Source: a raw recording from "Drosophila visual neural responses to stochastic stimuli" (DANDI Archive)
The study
The authors altered ion channel expression in single neuron types of the fly motion-detection circuit to ask how the timing of excitatory and inhibitory inputs relates to the speed tuning of motion detection. Direction-selective T4 cells receive excitation from Mi1 and Tm3 and inhibition from Mi4 and CT1.

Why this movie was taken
It is one of a set of Mi1 voltage recordings from control flies and flies expressing the sodium channel NaChBac in Mi1. This is a control female (Mi1_ArcLD, no manipulation listed). Mi1 neurons in the optic lobe of a living fly are imaged by two-photon microscopy (930 nm) with the voltage indicator ArcLight, which dims slightly on depolarisation. Visual stimuli were used in the session, but what was shown during this clip is not stored. One greyscale fluorescence panel; 195 frames, 0 to 59.69 s, about 0.31 s apart, each an average of 4 raw frames (6119-6898 of 8497). Times assume 13 Hz; the file also lists 3 Hz, taken as an error. Stored frames appear already motion-corrected, so jumps or black margins may occur; smoothed by 1 px, fixed contrast, gamma 0.8, no bleaching correction. Scale not recorded; orientation may be rotated or mirrored. Voltage signals may be too small to see; horizontal stripes or uniform flicker are probably stray stimulus light. The clip was not chosen for its content and may be uneventful.

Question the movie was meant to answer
How does ArcLight fluorescence of unmanipulated Mi1 neurons behave over time during a visual stimulation session, and does any change stand out from motion, bleaching or stray light?

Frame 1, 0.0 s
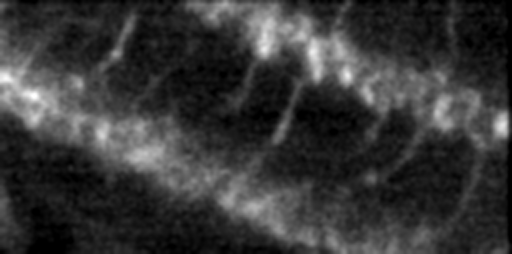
Mi1 neurons repeat once per visual column through the fly's medulla, each sending a thin neurite across the layers and arborising mainly in M1, M5 and M9/10. In earlier work, Mi1 receives lamina input, chiefly from L1, depolarises to light increments with graded potentials, and excites T4 dendrites in M10. There its timing relative to Mi4 and CT1 inhibition helps set speed tuning. This fly lacks NaChBac, so its Mi1 cells provide the native baseline.

Here the arbors of many Mi1 cells merge into two layers, joined by slender, slanting neurites that fade where they leave the optical plane. Fine processes also continue beyond the more clumped layer. That layer could therefore be M5, facing M9/10, or M1 with cell-body fibres entering it; one plane cannot decide.

ArcLight sits in the membrane, so the bright, column-like clumps and dim neurites probably reflect how much labelled membrane is in focus, and differences in expression, rather than voltage. A single frame cannot show whether these cells are resting or responding. Depolarisation would appear as slight dimming over time, and averaging over 0.31 s will blunt fast responses. The arbors and neurites look continuous, with no blebbing or fragmentation.

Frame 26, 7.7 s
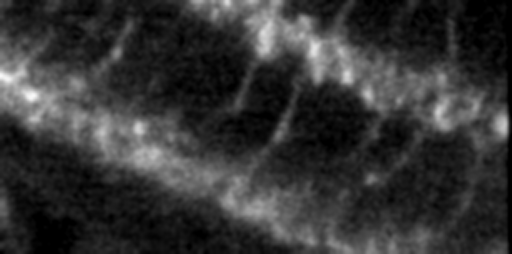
The Mi1 cells show no clear voltage response for most of these 7.7 s, but both arbor layers dim together at the end, as the brain moves. They keep their brightness until 6.8 s. Between 7.1 and 7.4 s the brain shifts by roughly a sixth of the ring-like arbor's width, and the clumped layer drops by about 10% and the opposite layer by about 6%, still so at 7.7 s.

Depolarisation would also dim ArcLight, so the sign alone cannot separate the two. The pattern can: the neurites' stretches nearest the clumped layer weaken and a faint neurite between the layers nearly vanishes, while fine processes beyond the clumped layer become clearer and a bright spot appears in the opposite layer. Dimming by voltage should not reveal some segments while hiding others. Slight movement through the optical plane, perhaps from muscle activity or haemolymph pumping, explains this better than voltage or growth.

Before the shift, the central neurite can be followed almost to the opposite layer, supporting the view that single Mi1 cells link the two layers. The ring-like arbor keeps its form, and bleaching is not obvious. Small graded responses could still be present, undetected by eye.

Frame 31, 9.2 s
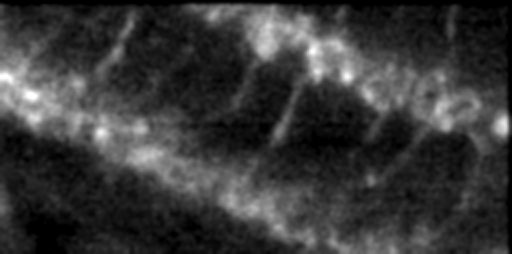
The Mi1 cells still show no clear voltage response; the brain drifts back from its shift and their brightness comes back with it. The clumped layer, about 10% dim at 7.7 s, is still 8% down at 8.3 s and at its earlier level by 9.2 s, while the opposite layer recovers to within 2%. A recovery that follows position this closely favours movement through the focal plane over repolarisation.

The returning plane also restores structure. At 8.9-9.2 s the central neurite's end near the clumped layer joins the arbor more clearly, and the faint neurite nearly lost at 7.7 s is back by 8.9 s, so it had only left focus.

By 9.2 s, neighbouring clumps near one end of the clumped layer resolve into a row of ring-like profiles with dim centres. They were blurred at 8.6 s, far too recently for arbors to rearrange, and frames from 0 to 7.1 s taken together show the same hollow arbors. The rings probably mark adjacent columns, with each Mi1 arbor's branches surrounding unlabelled processes, perhaps the endings of other columnar neurons. Small graded signals remain unresolved.

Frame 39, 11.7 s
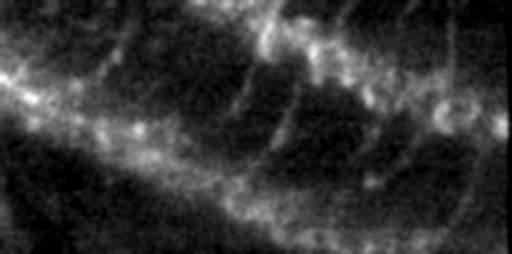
The Mi1 cells dim together at 11.7 s, but a new brain shift explains this better than a voltage response. Their arbors hold steady until 11.4 s. By 11.7 s the brain has moved abruptly, much as it did at 7.4 s, and the clumped layer is about 7% dimmer and the opposite layer about 10% dimmer than just before. ArcLight would dim on depolarisation too, yet other parts of the cells gain signal in the same frame.

Fine processes beyond the clumped layer sharpen, and one now reaches the arbor beside the persistent ring. In another cell, a bright trunk runs into a clump roughly in line with the neurite leaving its other side, suggesting one Mi1 main neurite passing through its own arbor. This fits M5 or an M1 layer entered by cell-body fibres. Meanwhile, the neurite leaving near the ring dims at its junction. Mixed gains and losses within one frame, with the tissue displaced too, favour movement over depolarisation.

The persistent ring stays clear while its hollow neighbours are harder to see in single frames, so one frame is a poor guide to whether an arbor is hollow.

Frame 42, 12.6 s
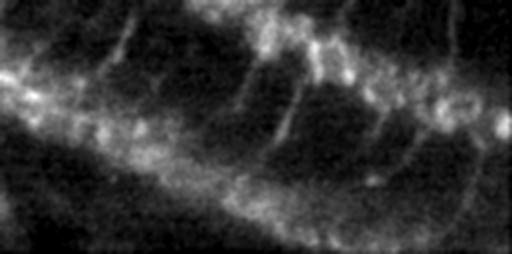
The Mi1 cells still give no recognisable voltage response; the brain is only starting to settle after the shift near 11.7 s. The clumped layer is dimmest at 12.0 s, about 14% below its earlier level, and both layers are still 7-8% down at 12.6 s, while the tissue stays displaced. A brief depolarisation could dim ArcLight, but the brightest arbors soften at 12.0 s and sharpen again by 12.3 s, which suggests movement within the averaged frames, and the dimming resembles that at 7.4 s, when the brain moved in the same direction.

Segments return unevenly. The neurite that had dimmed at its junction near the ring regains a kinked link to that arbor by 12.6 s, so it had only left focus. The central neurite brightens along its middle and reaches the clumped layer, while the trunk entering the neighbouring arbor fades.

The persistent ring looks broken at 12.3 s and whole at 12.6 s, and an arbor farther along the layer shows a dim centre. Changes this brief are close to the noise of a single frame, so they say little about the arbors themselves; branches around unlabelled processes remain plausible.

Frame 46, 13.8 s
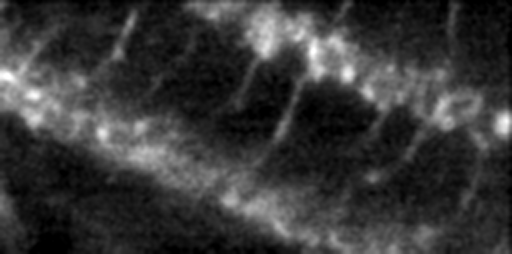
The Mi1 cells show no recognisable voltage response; the brain moves slowly back and their brightness recovers with it. The clumped layer returns from about 7% below its level before the shift to that level by 13.8 s, while the opposite layer, about 8% down at 12.6 s, stays about 5% down.

The returning plane traces out more of their wiring. A faint neurite seen only as a fragment at 12.6 s lengthens at 12.9 s and spans much of the gap between layers by 13.2 s, remaining visible to 13.8 s. Growth could not be that fast, so an existing neurite has come back into the plane, as it did after the 7.4 s shift.

The neurite beside the persistent ring now runs from its arbor to a bright spot in the gap. That spot is therefore probably part of this cell, either a small swelling or a bend running along the optical axis. A voltage change could brighten whole cells, but the faint neurite's near disappearance and return along with the brain's displacement points to focus. Fainter changes elsewhere are too close to frame noise to interpret.

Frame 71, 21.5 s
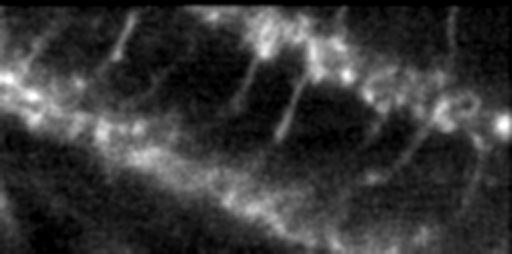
The Mi1 cells still show no recognisable voltage response over these 7.7 s, and their arbors keep their places. The brain probably shifts back and forth rather than drifting one way: it leaves its usual position at about 16.9-17.8 s and again near 20.0-20.3 s, returning within about a second each time. The clumped layer dims by several per cent during these excursions and recovers afterwards, so the dips follow movement. Neither layer dims progressively, and bleaching remains inconspicuous.

Neurite segments leave focus and return on the same schedule. The faint neurite between the layers weakens at 17.8 s and spans much of the gap again at 21.5 s. The neurite on the ring's other side extends almost to the opposite layer at 17.8 s, strengthening the case that each Mi1 cell links both layers. The neighbouring neurite repeatedly leads to the same bright spot, fading near its arbor at 17.8 s and recovering, so the spot is more securely part of that cell.

The central neurite's near and far stretches both persist through the interval. Such segment-by-segment changes fit a tilted focal plane better than depolarisation, though small graded signals could be hidden beneath them.

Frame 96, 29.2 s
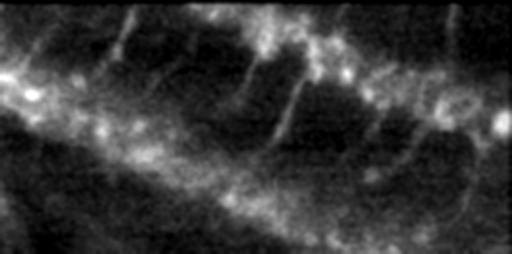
The Mi1 cells show no recognisable voltage response here, but their crossings between layers become clearer. The central neurite, which looked cut off at a thickened point at 21.5 s, continues past it at 24.0 s and bends toward the opposite layer. Taken over the whole interval, this far stretch is present throughout and the thickening stays in place, so the neurite had neither ended nor grown; its comings and goings in single frames are mostly noise.

A neighbouring neurite also turns sideways where it had seemed to stop, most clearly at 25.2 s and again when the frames are combined. Several Mi1 axons thus seem to kink partway across, perhaps around other fibres in the gap. The bright points could be small varicosities or bends along the optical axis.

The brain leaves its usual position at about 26.8-28.3 s and returns, and the clumped layer dims by about 5% meanwhile, repeating the earlier link between dimming and displacement. The neurite on the ring's other side remains traceable toward the opposite layer. Neither layer dims steadily, so bleaching remains inconspicuous; small graded signals remain unresolved.

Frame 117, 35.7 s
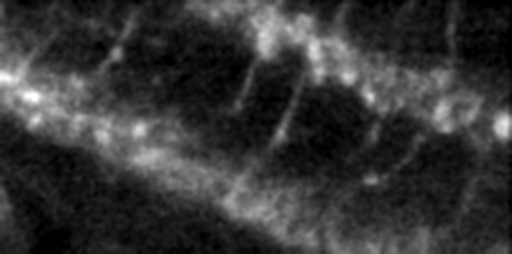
The Mi1 cells show no recognisable voltage response while the brain holds still, then change abruptly at the end as it starts to move. Arbors, neurites and both layers' brightness are steady until 35.4 s. Combined over that stretch, the central neurite can be followed past its thickening into the opposite layer, the clearest evidence yet that one cell links both.

By 35.7 s the brain has moved by more than a tenth of the ring arbor's width, and the clumped layer has dimmed by about 9% against 3% in the opposite layer. The central neurite still runs into the opposite layer, apparently to a bright clump near its far margin, while its stretch beside the clumped layer dims. Depolarisation would also lower ArcLight, but not mainly at one end of a cell, so focus is the likelier cause.

Other cells change unevenly too: the faint neurite between the layers nearly disappears, the one on the ring's other side weakens, and fine processes beyond the clumped layer emerge. Compact beads lie on several neurites. One has neurite visible on both sides, which makes small varicosities somewhat likelier than bends, though their contents and function remain unknown.

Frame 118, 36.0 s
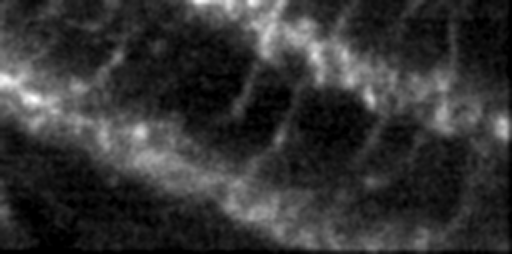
The Mi1 cells in both layers are now clearly dimmer, as the brain makes its largest move so far. Since 35.4 s the tissue has travelled about a quarter of the ring arbor's width, and compared with the preceding two seconds the clumped layer is 14% and the opposite layer 9-10% down. ArcLight dims on depolarisation, so a shared voltage response has the right sign. Movement is still the better explanation, because new parts of the same cells brighten at this moment and earlier dips came with smaller shifts in the same direction.

A bright trunk reappears beyond the clumped layer, entering an arbor in line with the neurite leaving its far side. This strengthens the case that a Mi1 main neurite passes through its own arbor, as expected at M5 or where cell-body fibres enter M1. The neurite on the ring's other side becomes traceable almost to the opposite layer, and the short neurite before the ring lengthens.

Meanwhile the ring blurs, the neurite leading to the bright spot fades along with that spot, and the faint neurite is lost. The central neurite still reaches the opposite layer, but its link to the bright clump is no longer clear, so that endpoint is uncertain. Some beads turn dimmer and elongated, so they are weak evidence for varicosities.

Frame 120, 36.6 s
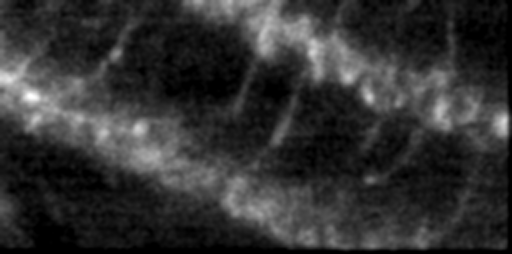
The Mi1 cells stay dim while the brain remains far from its usual position. It pauses or backs up only slightly at 36.6 s: the clumped layer goes from 17% below its level before the shift at 36.3 s to 14%, and the opposite layer from about 9% to 8-9%. This small partial recovery with position again fits focus better than a voltage change.

Some parts of the cells sharpen. The neurite leading to the bright spot is only a smear at 36.3 s, with faint signal beyond the spot. By 36.6 s it runs from its arbor, still dimmer than before the shift, and ends at a compact spot, so both had only lost focus. The ring also re-forms around its dim centre.

Other segments move the opposite way: the trunk beyond the clumped layer fades after 36.3 s, and the central neurite's stretch beside the clumped layer remains weak. Depolarisation would not produce this mixture. One bead is compact again with neurite on both sides, so its earlier elongation probably reflected defocus or motion, restoring some support for a varicosity there. The central neurite's thickening instead stretches along its axis, which fits a segment lying in the plane better than a round bead.

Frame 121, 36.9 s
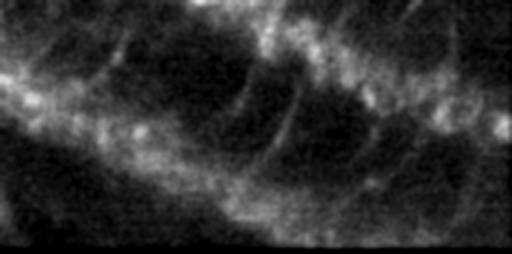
The Mi1 cells dim further as the brain moves farther from its usual position. Between 36.6 and 36.9 s the clumped layer falls to 19% and the opposite layer to 13% below their levels before the shift. Both layers dimming together could look like a shared depolarisation, but the drop comes with a fresh displacement and some segments appear as others fade.

The new plane shows that the bright-spot cell continues beyond its spot. At 36.6 s its neurite seemed to end there. By 36.9 s the stretch near its arbor has dimmed, but a faint continuation leaves the spot's far side and heads into the opposite layer. The spot is therefore a point along a crossing axon, not its end, and could be either a varicosity or a bend.

Neighbouring cells fit the same pattern. The central neurite tapers smoothly into the opposite layer with its thickening less distinct, and the short neurite beside the bright-spot cell appears longer than before the shift. Meanwhile the neurite on the ring's other side blurs, and the trunk beyond the clumped layer reappears. Voltage should not reveal new segments within 0.3 s, although small graded signals could be hidden beneath this motion.

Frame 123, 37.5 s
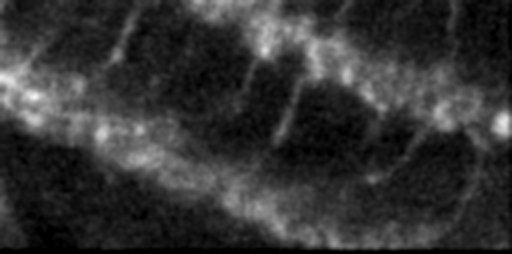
The Mi1 cells reach their dimmest at 37.2 s and begin to recover by 37.5 s, together with the brain's position. The clumped layer is 22% below its level before the shift at 37.2 s, when the tissue is displaced by about a third of the ring arbor's width, then 13% below at 37.5 s as it swings back. The opposite layer, down 11% and then 10%, recovers more slowly. Dimming that grows and shrinks with displacement points to focus and sampling of different membrane, not to a shared depolarisation.

The plane swings back toward the axon stretches nearest the clumped layer. The bright-spot cell regains most of its near stretch by 37.5 s, while the continuation beyond its spot, clear at 37.2 s, is lost. The central neurite also regains its near stretch, with a small bend joining it to its arbor; its far stretch looks weaker, but within frame noise. The gain of near stretches in both suggests that the axons run oblique to the plane.

The neurite on the ring's other side hooks out beside the ring and curves to the edge of the opposite layer, further evidence that Mi1 cells span both. The short neurite between the bright-spot and central cells fades, so not every axon shares this geometry. Arbors soften at 37.2 s and sharpen by 37.5 s, as motion blur would predict.

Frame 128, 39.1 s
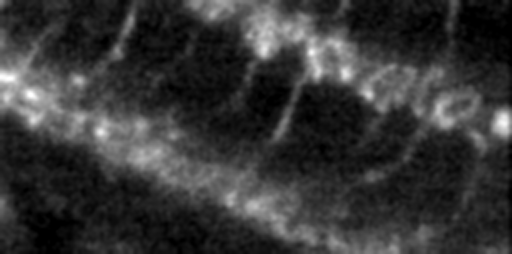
The Mi1 cells regain most of their brightness as the brain settles. By 39.1 s both layers are back to about 4-6% below their levels before the shift, and the tissue comes to rest near, but not quite at, its earlier position. The recovery is gradual and shared, like the displacement, so it gives no reason to infer repolarisation.

The plane again cuts the level where the arbors appear hollow. By 39.1 s the persistent ring is open and at least two other arbors along the clumped layer also enclose dim centres, with a looped profile between two of them. The same row can be seen when the calm seconds before 11 s are combined, so these hollow arbors are a fixed feature that blurs when the brain moves. Mi1 branches probably wrap unlabelled columnar processes. If this layer is M5, endings of L1 and L5 are plausible candidates, because their terminals define that layer [PMC5991427], but this label cannot identify them.

The crossing axons are restored in their earlier positions: the faint neurite and the near stretches return, and the bright spot is again a compact point at 38.8 s. The cells therefore came through the movement without visible damage.

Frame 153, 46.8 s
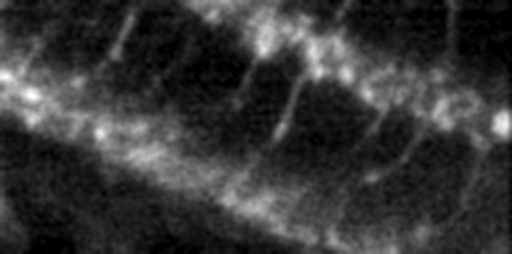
The Mi1 cells show no recognisable voltage response over these 7.7 s. The brain is calmer than around 36 s, but makes another small excursion at about 45.2-46.8 s, when the clumped layer is some 6% below its usual level. This is the familiar pairing of dimming with displacement.

The hollow arbors look less distinct in single frames: the loop between two of them blurs by 40.3 s and neighbouring arbors look filled in at 46.8 s. Combined over the interval, however, the same arbors still enclose dim centres, so they neither closed nor moved; noise and small focus changes hide them from frame to frame.

The faint neurite between layers is present by 44.3 s, weakens at 45.5 s during the excursion and returns, as it did in earlier ones. The central axon's stretch past its thickening toward the opposite layer varies only within frame noise and persists overall.

One axon nearer the far end of the opposite layer keeps a compact bead throughout, with dimmer axon continuing past it. That persistence favours a varicosity, though a fixed bend remains possible. The bright puncta in the opposite layer also persist without steady dimming, so bleaching stays inconspicuous.

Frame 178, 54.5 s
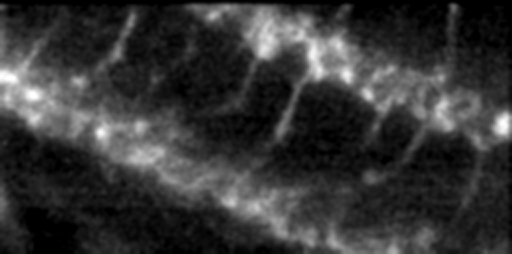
The Mi1 cells show no recognisable voltage response, and their wiring looks the same as before; most flickers in this interval are no larger than frame noise. The axon beside the central one gives the clearest view. At 46.8 s it seemed to stop at a small bead, but by 52.0 s, and again at 54.5 s, it turns sideways there and continues faintly into the gap. The same turn was seen at 25.2 s and is present whenever a calm stretch is combined, so a fixed kink in the axon is now much more likely than an ending.

The central axon's stretch beyond its thickening persists across the interval, still joining the two layers. The persistent ring is clearly hollow at 50.5 s and less so at 53.2 s, a brief change that noise could produce. The bead near the far end of the opposite layer keeps its place on a gently bent axon, so both a varicosity and a bend remain possible.

The brain moves slightly several times, ending close to the position it held before 36 s. Neither layer dims progressively, so bleaching remains inconspicuous, although small graded signals could be hidden.

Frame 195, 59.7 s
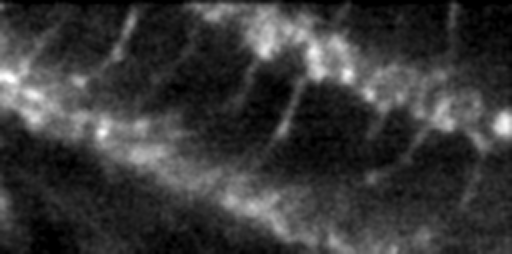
The Mi1 cells end the minute without a recognisable voltage response. The brain makes one more small shift after 57 s, and the faint neurite between the layers, clear at 55.4 and 57.2 s, weakens by 58.8 s and recovers by 59.7 s. The bright-spot cell's stretch before its spot also dims a little around 57.8 s, within frame noise, then returns.

The axon beside the central one shows its sideways turn weakly in single frames, but the turn is still there when this interval is combined, in the same place as before. A fixed kink therefore remains the best reading. The persistent ring stays hollow through 58.8 s, then softens.

Across the clip, movement accounts for the clear changes, including the dimming of both layers by up to 22% and 13% around 37 s. Apart from that, they fade by only about 2% over the minute, so bleaching is slight. Once displacement is allowed for, each layer's brightness still scatters by about 1-2% per frame. This does not mean Mi1 was silent: small graded signals would probably emerge only from motion-checked traces averaged over known stimuli.

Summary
Mi1 neurons repeat once per medulla column. In earlier work, they receive lamina input, mainly from L1, depolarise to light increments and excite T4. Here their arbors form two layers joined by slanting axons. One plane cannot decide whether these are M5 and M9/10, or M1 and M5.

No Mi1 cell showed a recognisable voltage response in 59.7 s. The brain instead moved repeatedly through the focal plane, abruptly at 7.4, 11.7 and 35.7-37.5 s and more gently otherwise. Each larger move dimmed both arbor layers, most at 36.9-37.2 s, when the clumped layer fell by 22% and the opposite layer by 13%. Stretches of axon near the clumped layer faded while a trunk beyond that layer and a continuation past one bright spot came into view. When calm stretches are combined, the central axon and others span the gap, supporting single cells linking both layers. The same hollow arbors, kinks and beads recur before and after 36 s, without blebbing or fragmentation, so the cells were structurally stable over the minute.

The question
This movie answers the question partly. ArcLight in these unmanipulated Mi1 cells stays broadly steady: outside the large shifts both layers fade by only about 2% over the minute, so bleaching is slight. One change does stand out, the shared dimming at 35.7-37.5 s. Its sign matches depolarisation, but it grows and shrinks with the brain's displacement, follows the same relation as the smaller dips, and comes with new segments appearing. Focus change is therefore the better explanation, though a voltage contribution cannot be excluded. I saw no clear stray-light event.

The movie cannot show that Mi1 was silent. Stimulus times are missing, averaging blunts fast signals, and movement could hide graded dimming of a few percent. This clip alone says nothing about NaChBac.

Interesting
1. Several neighbouring arbors enclose dim centres at fixed positions, early (before 11 s) and late (after 38 s). Mi1 branches may wrap unlabelled columnar processes, possibly endings of L1 or L5 if this layer is M5, which those terminals define [PMC5991427]. Hollowness is fairly certain; the partner's identity is a guess. Two-colour labelling or connectome reconstructions could test it.

2. Compact beads stay at fixed points on crossing axons, such as the central thickening and the bright spot, past which the axon continued at 36.9-37.2 s. They could be varicosities, perhaps holding mitochondria or synapses between the main layers, or bends along the optical axis. Confidence is low, because bead shape changed with focus. Volume imaging with mitochondrial and presynaptic markers would decide.

3. The axons differ in course: the central one is nearly straight, the one beside it turns sideways partway across (25.2, 54.5 s), and the one beside the ring hooks and curves (37.5 s). This could reflect medulla curvature or detours around other fibres. The difference is fairly certain, its cause unknown. A z-stack with neighbouring columns labelled would show whether column axes fan out or single axons detour.

